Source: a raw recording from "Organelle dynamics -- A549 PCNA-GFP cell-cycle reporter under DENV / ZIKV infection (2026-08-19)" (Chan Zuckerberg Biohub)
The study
Live A549 human lung adenocarcinoma cells with endogenously tagged PCNA-GFP, a cell-cycle reporter that marks S-phase replication foci, were left uninfected (well B2) or infected with Dengue (B3) or Zika virus (B4), each at MOI 5, with 25 fields per well and 70,000 cells seeded per well. They were imaged in 3D on the mantis correlative label-free and light-sheet microscope.

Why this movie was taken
It is one of 25 fields of the Zika well, part of a collection following organelle and cell-cycle markers during infection. It was not chosen for its content and may be uneventful. Left: PCNA-GFP (white), an archive projection that may not span the full cell depth, gamma 0.55, fixed contrast; the brightest parts can saturate. Right: label-free phase of the same field, one plane. 67 frames, 30 min apart, from 5 to 38 h after infection; 0.227 µm per pixel in the 1194 by 832 file. Infection precedes the first frame. No channel shows which cells are infected. Bleaching, drift and focus are uncorrected. Fields of one well can overlap, so they are not independent replicates.

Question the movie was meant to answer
How do PCNA signal, cell-cycle behaviour and cell morphology behave over time in a Zika-exposed culture, and how does this compare with the uninfected and Dengue wells?

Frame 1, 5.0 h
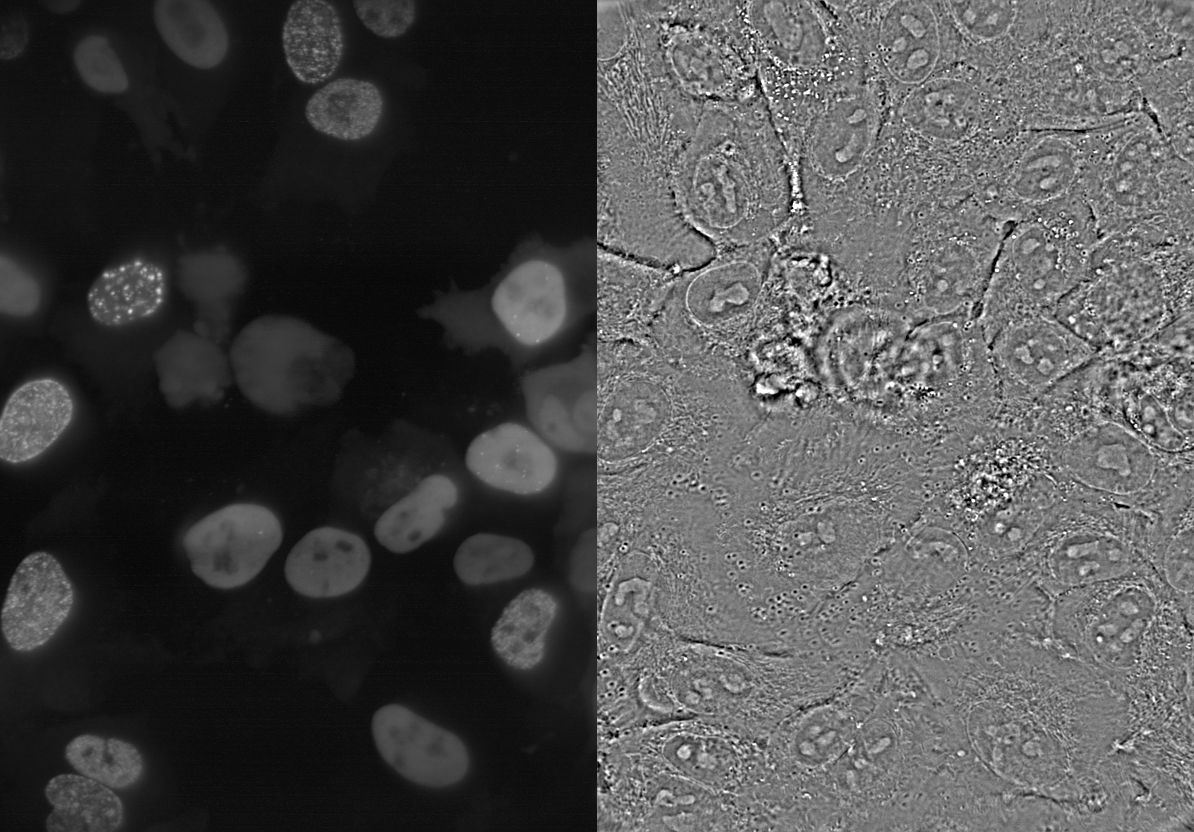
These A549 cells, a lung adenocarcinoma line, report their own cell-cycle position through PCNA, the sliding clamp that holds DNA polymerase on its template. In G1 and G2, PCNA is mostly free in the nucleoplasm; in S phase it loads at replication forks, as many fine foci early and fewer, larger ones late, when heterochromatin is copied. When the nuclear envelope breaks down at mitosis, it spreads through the cell. Zika copies its RNA on remodelled ER membranes, so any effect on PCNA would be indirect, through stress, innate signalling, cell-cycle arrest or death.

At 5 h the culture is an asynchronous, cycling population. Several nuclei carry dense fine foci, consistent with early to mid S phase, and one beside the central cluster has large, partly peripheral foci typical of late S. Others hold smooth PCNA excluded from the nucleoli, as in G1 or G2; a few sparse dots in some may mark the end of replication. Most cells are flat and spread, with intact nuclear outlines and nucleoli in phase. In the central cluster, two small blebbing cells lie close together with dim PCNA and no clear nucleus, as daughters just out of mitosis do, although dying cells can look alike. The larger rounded cell beside them could be mitotic or dying. This early, with infection unmarked, I would not attribute them to Zika.

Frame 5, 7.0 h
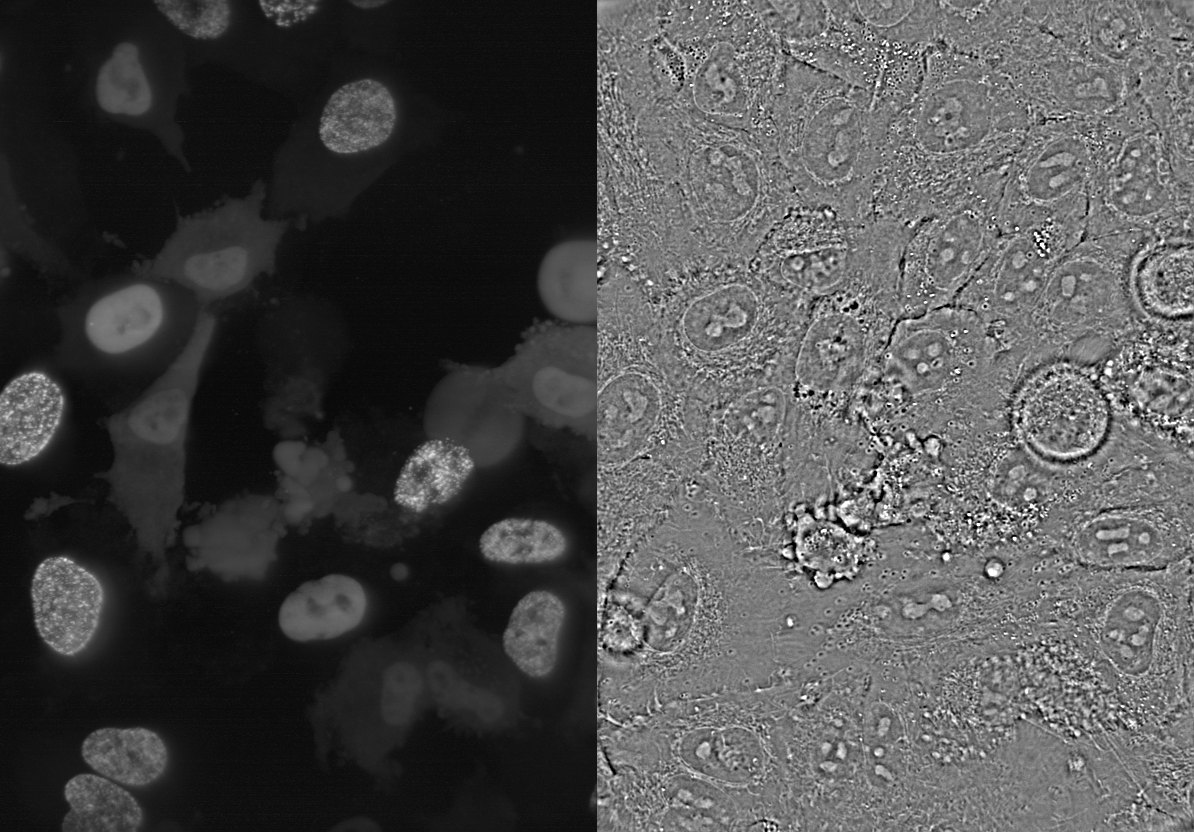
The culture is cycling briskly, with no visible block at 7 h that could be assigned to Zika. Two central nuclei and one near the top go from smooth PCNA to dense foci, the G1/S switch as clamps load at firing origins; one takes about an hour. The late-S nucleus loses its large foci within an hour and turns smooth as it enters G2. Three nuclei with sparse dots at 5 h also turn smooth, then round up and lose their nuclear boundary, supporting those dots as the tail of replication. One of them, below centre, has spread its PCNA through the cell by 6.5 h and is probably the blebbing pair now.

A lower cell has become two blebbing daughters by 6 h; these then flatten and regain dim PCNA nuclei by 6.5–7 h. The two small cells of the central cluster do the same, spreading with dim nuclei by 6.5 h, which confirms them as newly divided daughters. Envelope re-formation and PCNA import therefore take about an hour here. The largest rounded cell stays round through 6.5 h, then leaves only faint PCNA, so it probably died or detached.

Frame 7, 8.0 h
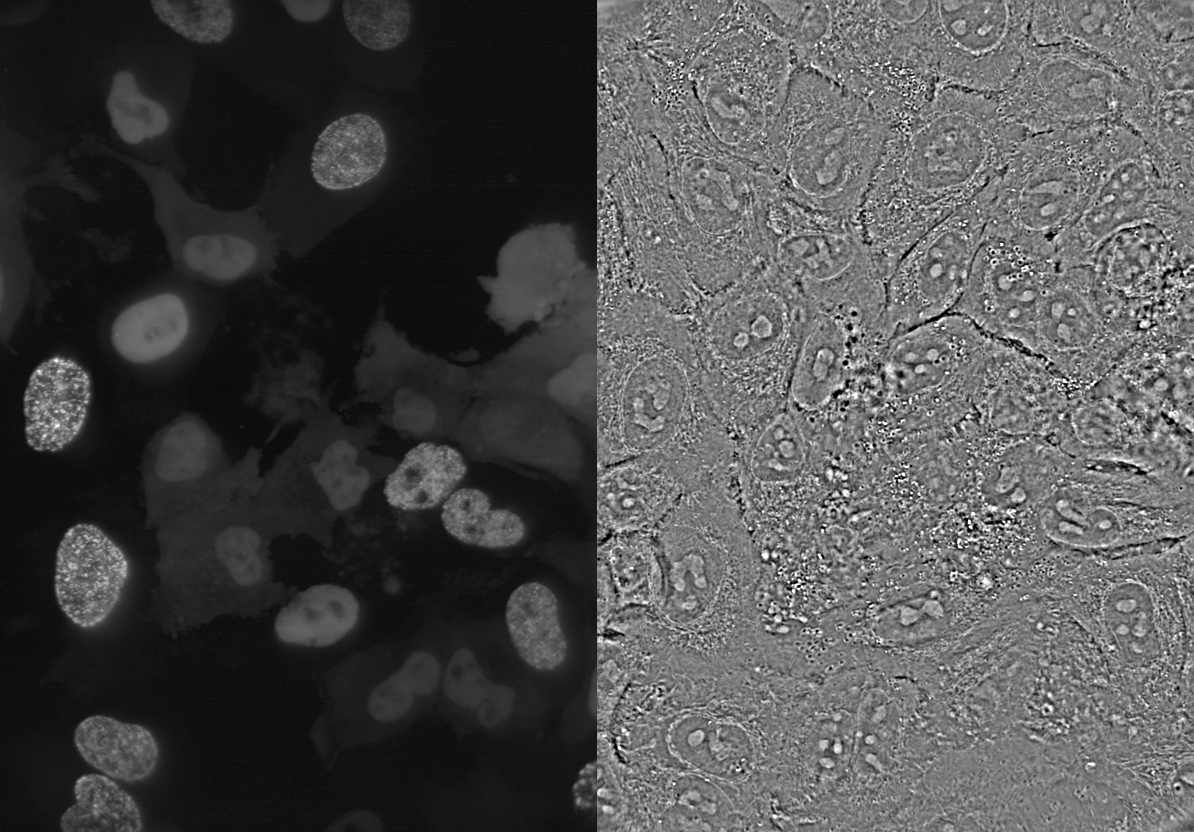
The main event is mitotic exit: rounded cells finish dividing, respread and enter early G1, so nothing here suggests a mitotic block. The central blebbing pair confirms itself as daughters: the upper has a lobed PCNA nucleus by 7.5 h, and by 8 h both are flat with nucleoli-excluding nuclei. Blebbing subsides as they respread, probably because cortical contractility relaxes while adhesions re-form; re-formed envelopes import PCNA, though much remains cytoplasmic. The round cell to their right gives way by 7.5 h to two spreading cells, probably daughters, and the one at the right edge also loses its smooth outline. The lower pair's nuclei become larger and clearer.

Replication continues alongside. At the top edge, one nucleus swaps coarse late-S foci for smooth PCNA between 7.5 and 8 h, while its neighbour appears to gain fine foci. Two central nuclei stay smooth.

Several intact nuclei in phase have no detectable PCNA-GFP, so this readout covers only some cells.

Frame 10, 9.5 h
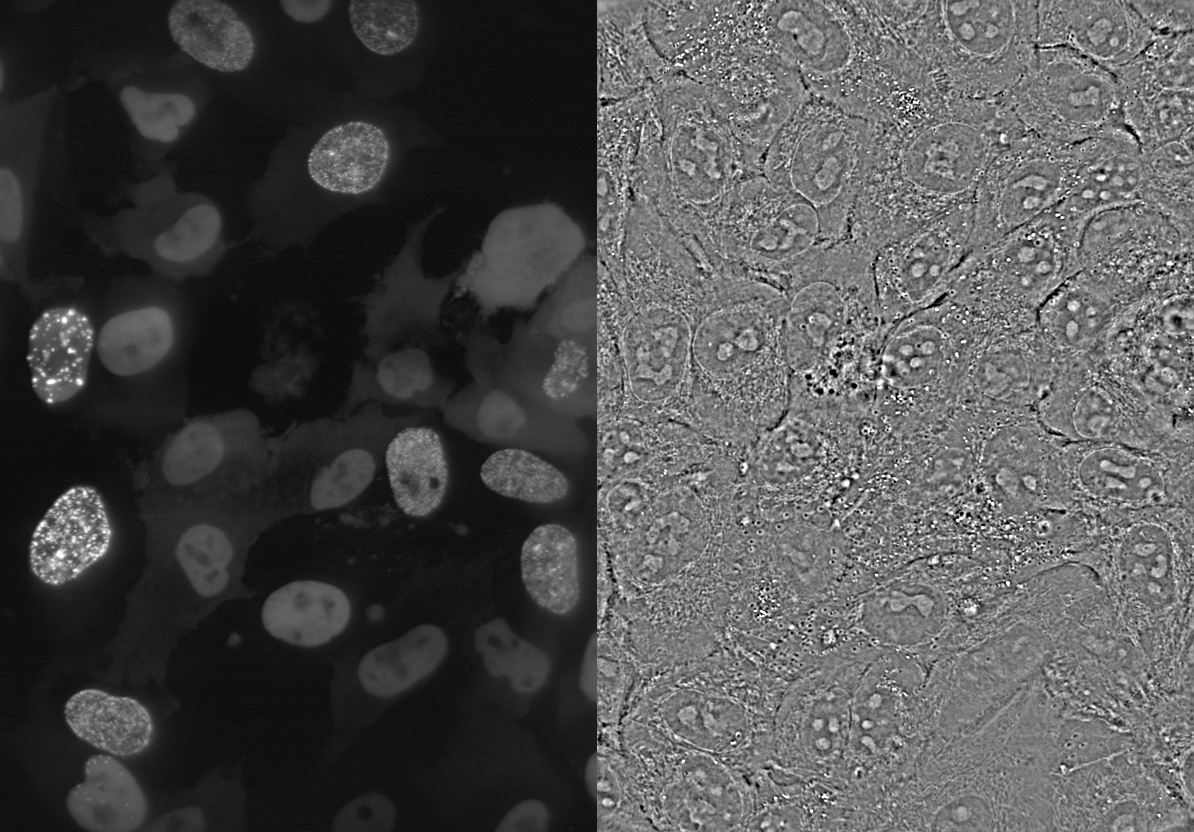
Replication is advancing through its programmed order, early regions to heterochromatin, with no sign of a stalled S phase. The clearest case is the upper of two left-edge nuclei: its dense PCNA foci brighten and coarsen by 9 h, then resolve by 9.5 h into fewer, large clusters, many peripheral, against a clearer nucleoplasm. This is probably clamp concentrating where late heterochromatin is copied. The lower neighbour follows the same course but lags. At the bottom left, another nucleus thins to sparse foci by 9 h and is smooth by 9.5 h, consistent with entering G2.

The central daughters stay free of foci while their nuclei grow and some lobes round out, as expected of early G1. A right-edge nucleus gains fine foci by 8.5 h, probably starting S phase. The cell above it smooths its ragged margin but still shows no distinct PCNA nucleus, so abnormal mitotic exit and early death both remain possible.

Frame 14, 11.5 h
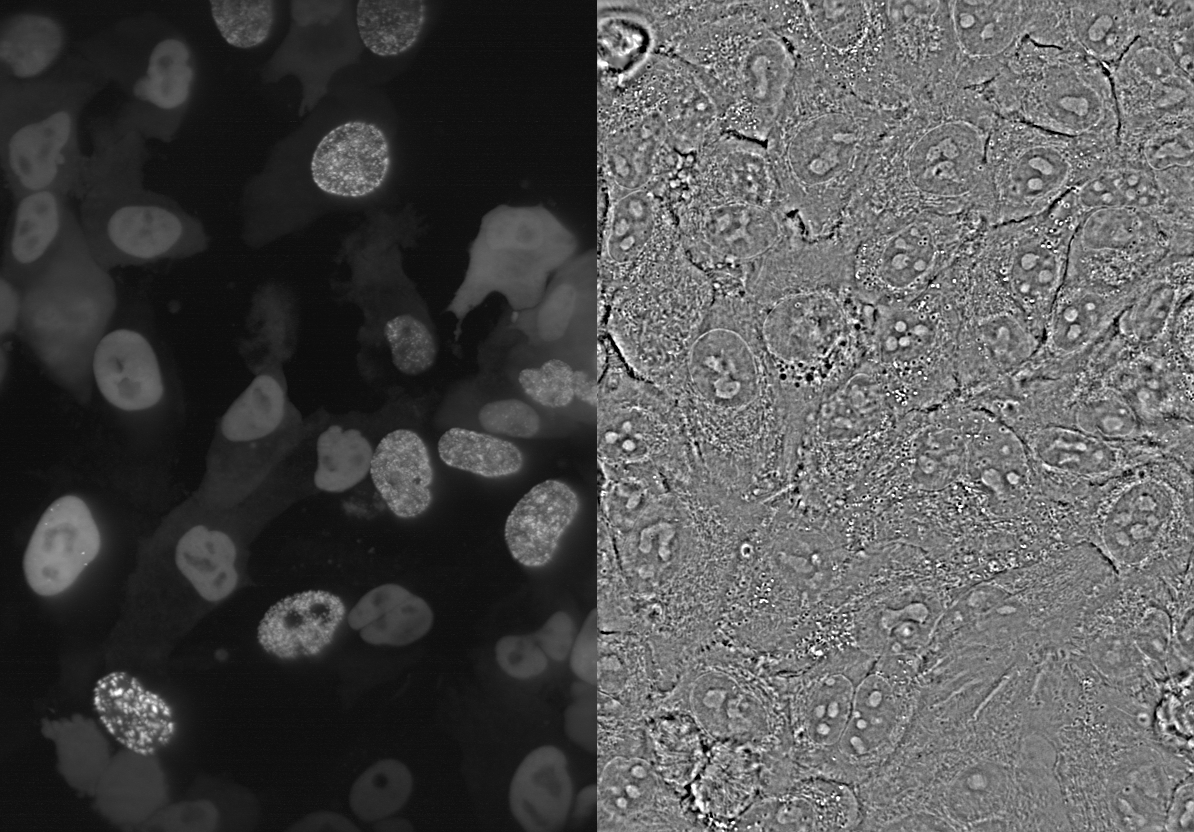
Cells are completing S phase and going on to divide, so replication, a short G2 and mitosis still run in sequence, with no arrest I could attribute to Zika. The bottom-left nucleus that turned smooth at 9.5 h confirms it was in G2: its cell is round with dispersed PCNA by 11 h and two blebbing daughters by 11.5 h. The upper left-edge nucleus is nearly free of its late-S clusters by 10 h, then at 11.5 h its PCNA fills the cell, consistent with envelope breakdown after about 1.5 h of G2.

Its lower neighbour coarsens until 10.5 h, then drops to sparse dots by 11 h. Clamps probably unload quickly as the last heterochromatin finishes.

The smooth nucleus below centre gains foci by 10.5 h. A small nucleus right of centre, possibly a recent daughter, gains foci by 11 h; that would mean a short G1. The ragged right-hand cell survives, polygonal, still without clear nuclear PCNA.

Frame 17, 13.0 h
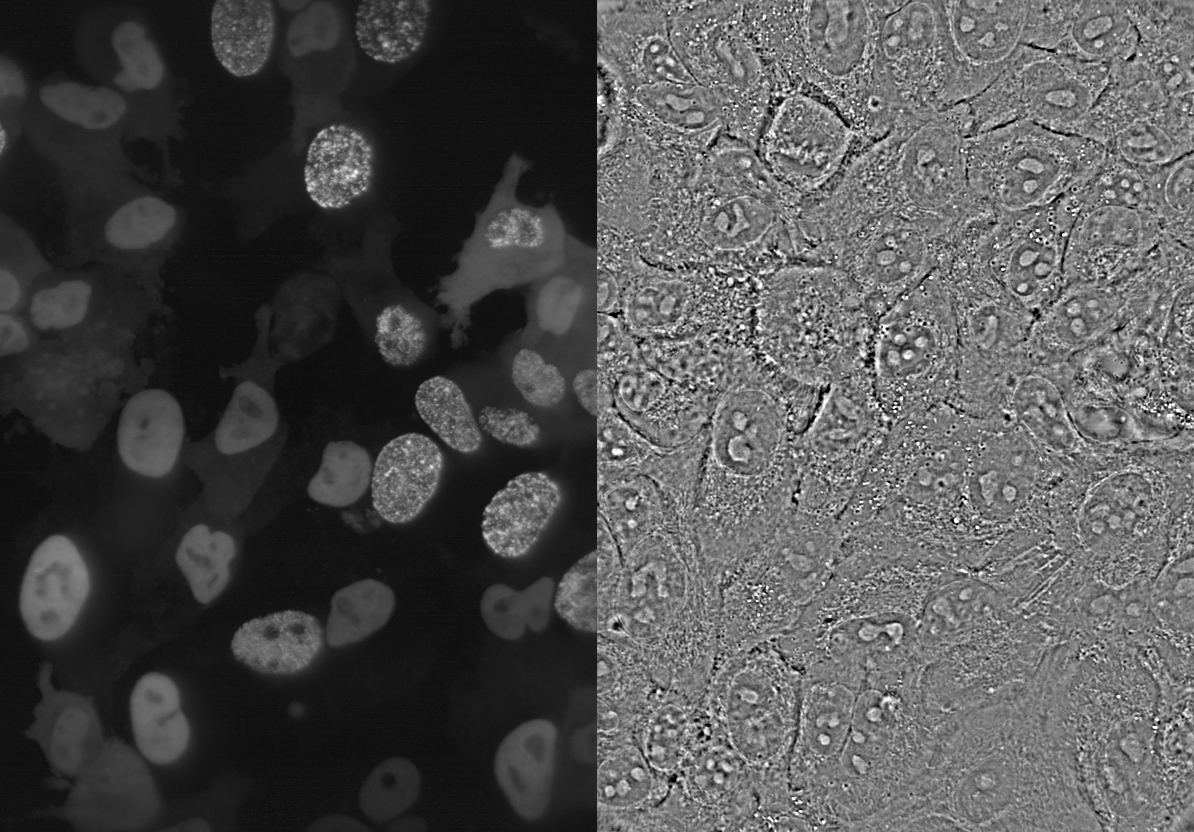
The ragged right-hand cell is now loading PCNA onto its chromatin, so it is probably entering S phase and not dying. A small, irregular nucleus with coarse foci emerges by 12.5 h and sharpens by 13 h, while much PCNA stays cytoplasmic. A leaky envelope or poor import after faulty mitotic exit could explain this, since DNA-bound clamps would still concentrate; damage repair foci are an alternative.

Elsewhere the cycle runs normally. The bottom-left late-S nucleus loses its large clusters within 30 min and is smooth by 12.5 h, as clamps unload on entry into G2. The left-edge nucleus above it sheds its last dots and remains in G2. Two small right-hand nuclei strengthen their foci, and the uppermost bright nucleus coarsens, advancing through S.

The left-edge mitotic cell becomes two rounded bodies by 12 h, probably daughters, which then flatten. The bottom-left daughters respread, at least one with a PCNA nucleus. An upper-left cell without detectable PCNA contracts around a chromosome-like band, probably metaphase. There is still no clear Zika effect.

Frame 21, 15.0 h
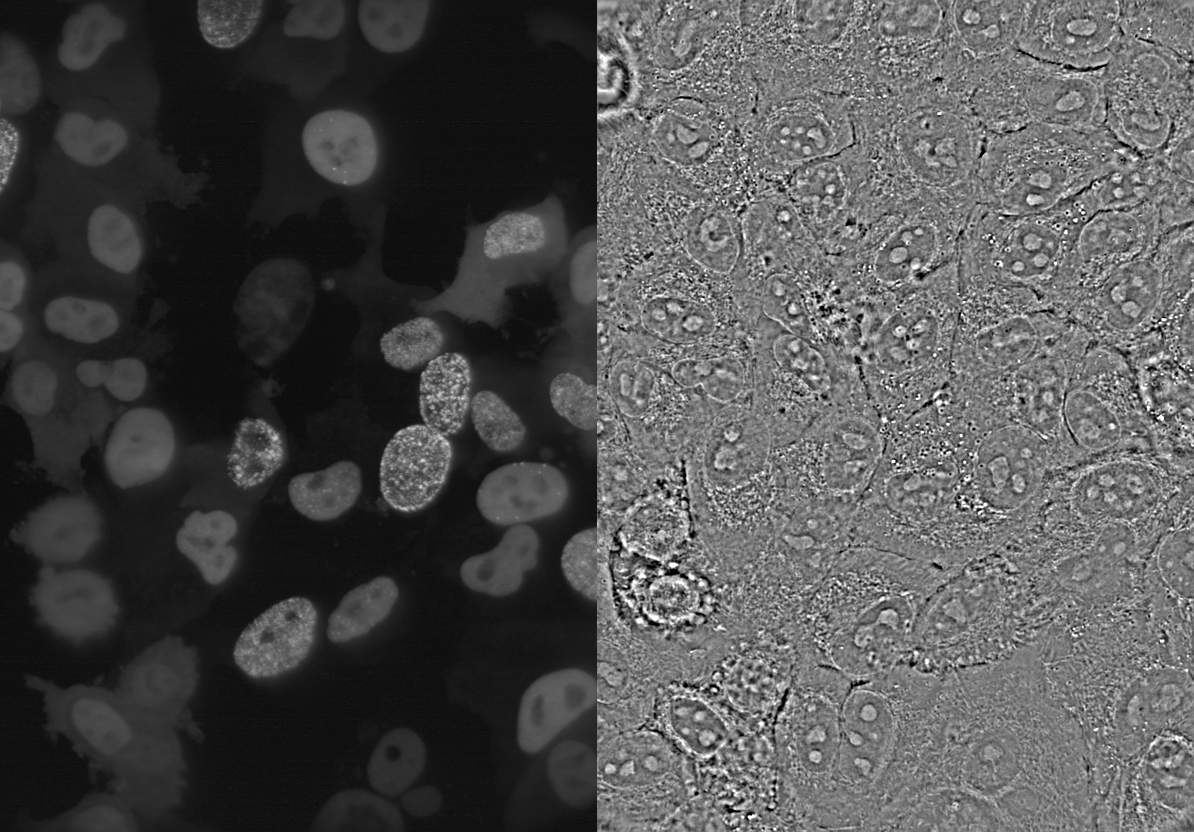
Three more nuclei finish replicating and two G2 cells divide, so S, G2 and mitosis remain coupled, with no visible Zika block. The right-of-centre nucleus gathers PCNA into large late-S clusters by 14 h, keeps fewer on a cleared nucleoplasm at 14.5 h, then is almost smooth by 15 h, probably as clamps unload from the last heterochromatin. The bright upper nucleus and its top-edge neighbour do the same, each within 30 min.

The bottom-left nucleus, smooth by 12.5 h, rounds into mitosis by 14 h and gives two blebbing daughters by 14.5 h, a G2 of about 1.5 h. The left-edge nucleus waited longer, perhaps 2–3 h, before its PCNA filled the cell at 14.5 h; two rounded daughters follow by 15 h.

A nucleus left of centre, one of the two daughters seen leaving mitosis at 5 h, gains faint dots, then dense foci within 30 min, a G1 of nearly 10 h. Its sister, now farther up and left, stays smooth: sisters need not enter S together, and in other cells their G1 lengths are only partly correlated (PMC5364389). The two central daughters of the 7 h division are also still smooth or just gaining dots. The ragged cell's foci become finer in a more regular nucleus, favouring S phase over repair, despite persistent cytoplasmic PCNA.

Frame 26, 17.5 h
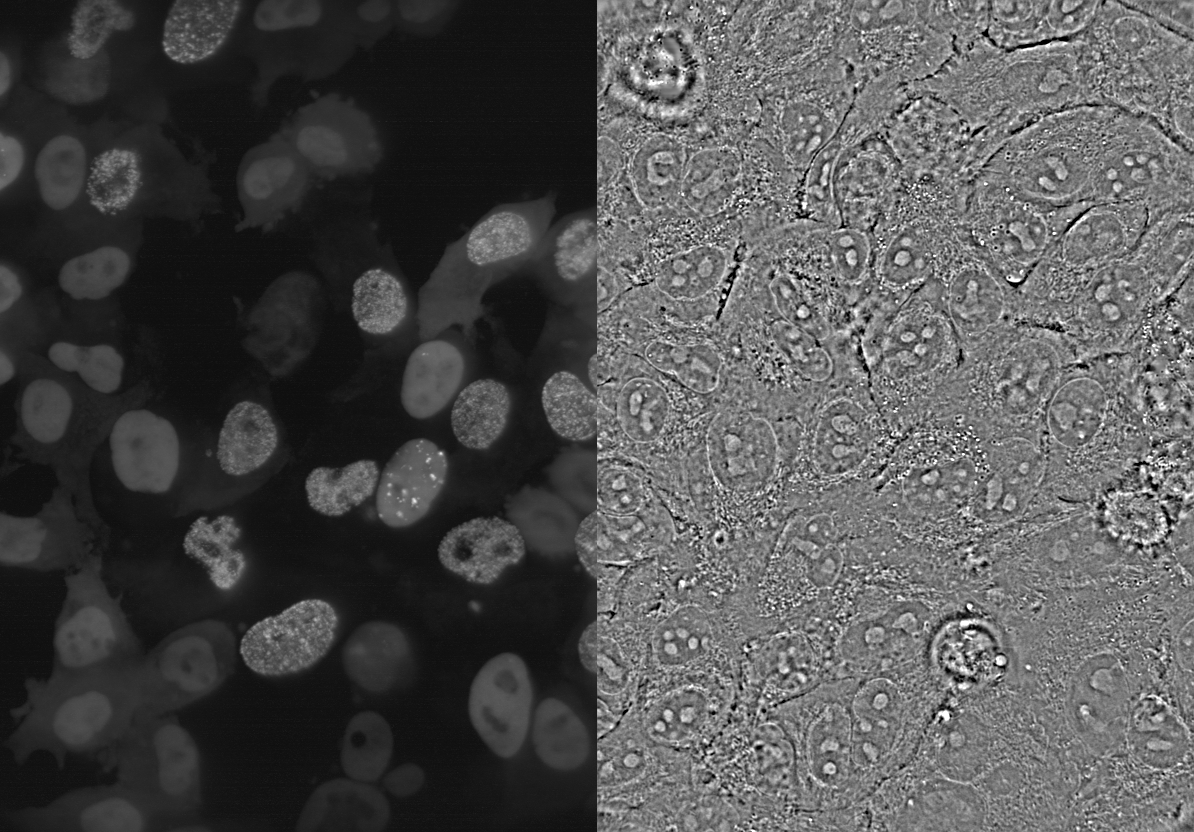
One cell dies abruptly, while the rest keep cycling. Below centre, a small smooth nucleus, one of the two daughters born at 6 h, is intact at 15.0 h; by 15.5 h its cell has burst into blebs and PCNA is dim and dispersed. By 16.5 h it is a compact rounded body, still there at 17.5 h. Violent blebbing without daughters fits apoptosis, probably losing nuclear integrity. Its sister, a lobed nucleus to the right, instead gains dots at 15.5 h and dense foci by 16.0 h. Zika could have triggered the death, but one unmarked death cannot show that.

The two sisters of the central 7 h division both carry dense foci by 15.5 h, so they enter S together after a G1 of about 8.5 h. One is deeply lobed, so nuclear shape does not block origin firing.

Two central nuclei gather PCNA into large clusters, then lose most within 30 min, the upper by 16.5 h and the lower by 17.5 h. They began S at about 5.5 and 7 h, so each spent about 10.5–11 h copying its genome. The bright upper and right-of-centre cells divide after roughly 1.5–2 h of G2. The upper pair already shows PCNA nuclei at 17.5 h; the right-of-centre pair is still blebbing with PCNA throughout.

